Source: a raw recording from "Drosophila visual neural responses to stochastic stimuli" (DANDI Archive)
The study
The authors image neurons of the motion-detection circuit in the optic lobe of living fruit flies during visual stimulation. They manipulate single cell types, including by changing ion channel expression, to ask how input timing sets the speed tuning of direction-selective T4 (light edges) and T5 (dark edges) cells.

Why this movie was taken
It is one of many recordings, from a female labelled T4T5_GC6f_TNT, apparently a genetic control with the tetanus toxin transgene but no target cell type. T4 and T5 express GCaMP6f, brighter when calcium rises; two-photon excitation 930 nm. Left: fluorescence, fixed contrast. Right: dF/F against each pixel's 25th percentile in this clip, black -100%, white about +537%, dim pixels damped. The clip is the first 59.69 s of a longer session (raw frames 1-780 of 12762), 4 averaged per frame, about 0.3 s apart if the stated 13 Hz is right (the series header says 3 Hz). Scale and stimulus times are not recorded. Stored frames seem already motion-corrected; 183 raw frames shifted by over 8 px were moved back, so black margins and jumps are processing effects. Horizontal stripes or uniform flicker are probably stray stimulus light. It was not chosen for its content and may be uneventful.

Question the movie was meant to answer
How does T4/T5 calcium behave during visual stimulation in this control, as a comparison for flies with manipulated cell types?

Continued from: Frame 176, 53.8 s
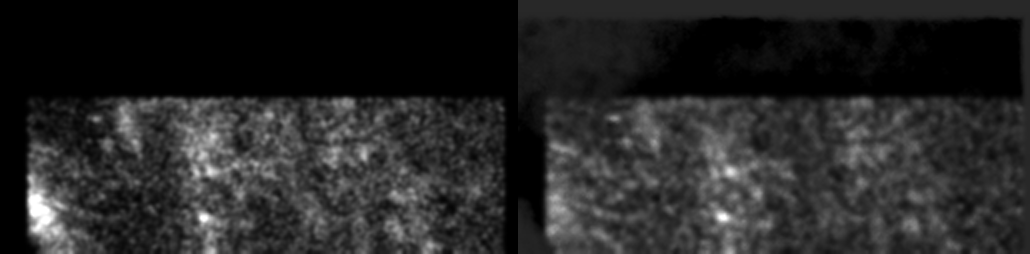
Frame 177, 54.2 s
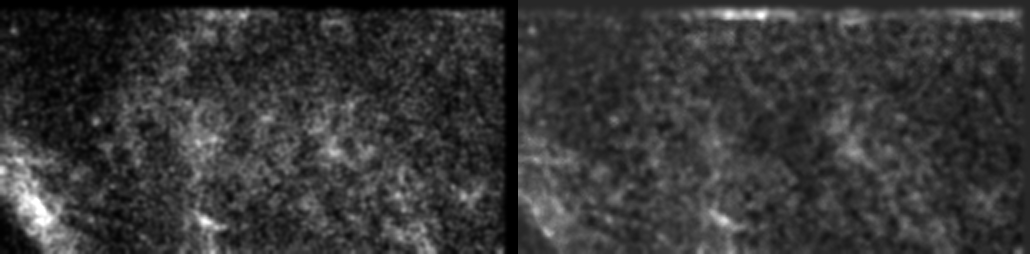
The fly's brain swings back to about its usual lateral position within 0.3 s, so this excursion was much briefer than the one around 30 s. The arc and the full corner mass re-enter the field. The mass is bright in raw fluorescence and clearly above its dF/F baseline. Calcium entry could do this, but the mass was also raised before the jump as new processes emerged from it, so a plane that cuts it differently is at least as likely.

Most central T4/T5 processes lose signal on return, while two local groups do not. The spot at the lower end of the central patch stays bright in dF/F and becomes a short oblique process. A looser cluster farther from the corner mass, diffuse at 53.8 s, becomes more distinct. Continued calcium entry could sustain both, since GCaMP6f would only partly decay in 0.3 s. However, the tuft near the upper compact spot fades and the neurite leaving the mass is nearly lost, so depth has probably changed as well. The upper compact spot remains but is weaker in dF/F, again arguing against a field-wide response.

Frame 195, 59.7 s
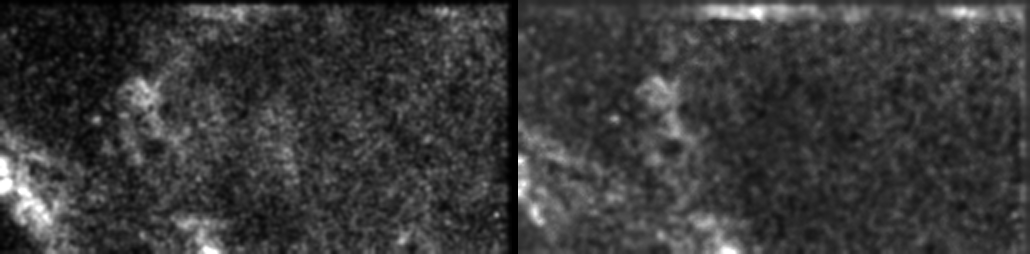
The T4/T5 processes flicker between local groups, fall quiet, then begin what is probably a new visual response as the clip ends. The lower-end spot and a cluster farther from the corner mass are bright at 54.2 and 56.0 s. In between, at 55.1 s, the spot weakens while branching strands in the central patch rise in dF/F. A separate process near the far edge flares at 54.5 and 55.4–55.7 s, then again at 56.9–57.5 s. Calcium could enter different neurites in turn, but recurrence of the same set suggests the brain revisiting a plane, and other control flies show no wave then.

By 58.8 s nearly all neurites are near resting calcium, so nothing earlier left lasting activation. Background light starts to rise at about 57 s, as it did from 8 s. At 59.7 s a looped process at the arc's lower end, the lower-end spot and the corner mass brighten together within 0.3 s, while the farther processes stay low. The same regions led the outward wave at 11.1 s, a similar delay after the background began to brighten, so this is probably the start of another bright-edge response in T4. A single frame cannot exclude refocusing.

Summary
T4 and T5 neurons compute the direction of moving light and dark edges, respectively. When they are depolarized, calcium enters their neurites and GCaMP6f brightens. With apparently no cell type expressing tetanus toxin, their inputs should be intact.

Four waves of activation crossed the T4/T5 processes: away from the corner mass at 11.1–12.9 and 23.1–25 s, and toward it at 34.8–36.0 and 46.8–48.3 s. A fifth probably began at 59.7 s. Three other control flies of the dataset show waves in the same directions within about a second of these times. Dim background outside the tissue, probably stray screen light, rises around the first and third and falls around the second and fourth. The waves are therefore probably retinotopic responses to bright (T4) and dark (T5) edges moving one way, then the other. Between waves the neurons were mostly near resting calcium, as at 13.5–22.8 and 36.6–42 s.

Brightenings at 0.9–5.5, 27.7–32.3 and 52.3–56.0 s have no equivalent waves in the other flies. Many accompanied brain displacements, probably caused by the fly's muscles, and structures replaced one another as if sliding through focus. The brain probably visits at least two depths, and some third-wave brightness may also reflect movement.

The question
The movie answers the question in part. In this control, T4/T5 calcium is low at rest and rises in brief, ordered waves when an edge probably crosses the visual field; the dark-edge wave at 46.8–48.3 s is clearest, with dF/F above 400% and the brain laterally steady. Waves in the same direction lit overlapping processes, while opposite waves lit largely different ones, here and in two other controls. This fits axons sorted by preferred direction into lobula plate layers (PMC5582866), though depth changes weaken the comparison here. Stimulus times are inferred, not recorded, and brain movement contaminates about a quarter of the minute. Speed tuning and a comparison with manipulated flies cannot be judged from this clip.

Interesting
1. The corner mass brightened about two-fold with both bright-edge waves and not with the dark-edge waves, and the corresponding band did the same in two other control flies. It may be the innermost medulla, where T4 dendrites arborize while T5 dendrites lie in the lobula (PMC6361130). I have moderate confidence, because the mass also brightened during brain movements. A medulla marker, or T5-only labelling, would test this.

2. Brain movement came in bouts, especially 28–36 s. The fly may have been contracting its head, proboscis or body muscles. I am confident of the bouts, but not of their cause. Filming the fly and co-expressing a calcium-insensitive red fluorophore would separate movement from activity.

3. A branching process in the central patch flared at 42.8 s and faded by 43.4 s while the background light was steady. It could be spontaneous calcium entry or axial drift. My confidence in activity is low to moderate. Fast volumetric imaging with a static screen would test it.

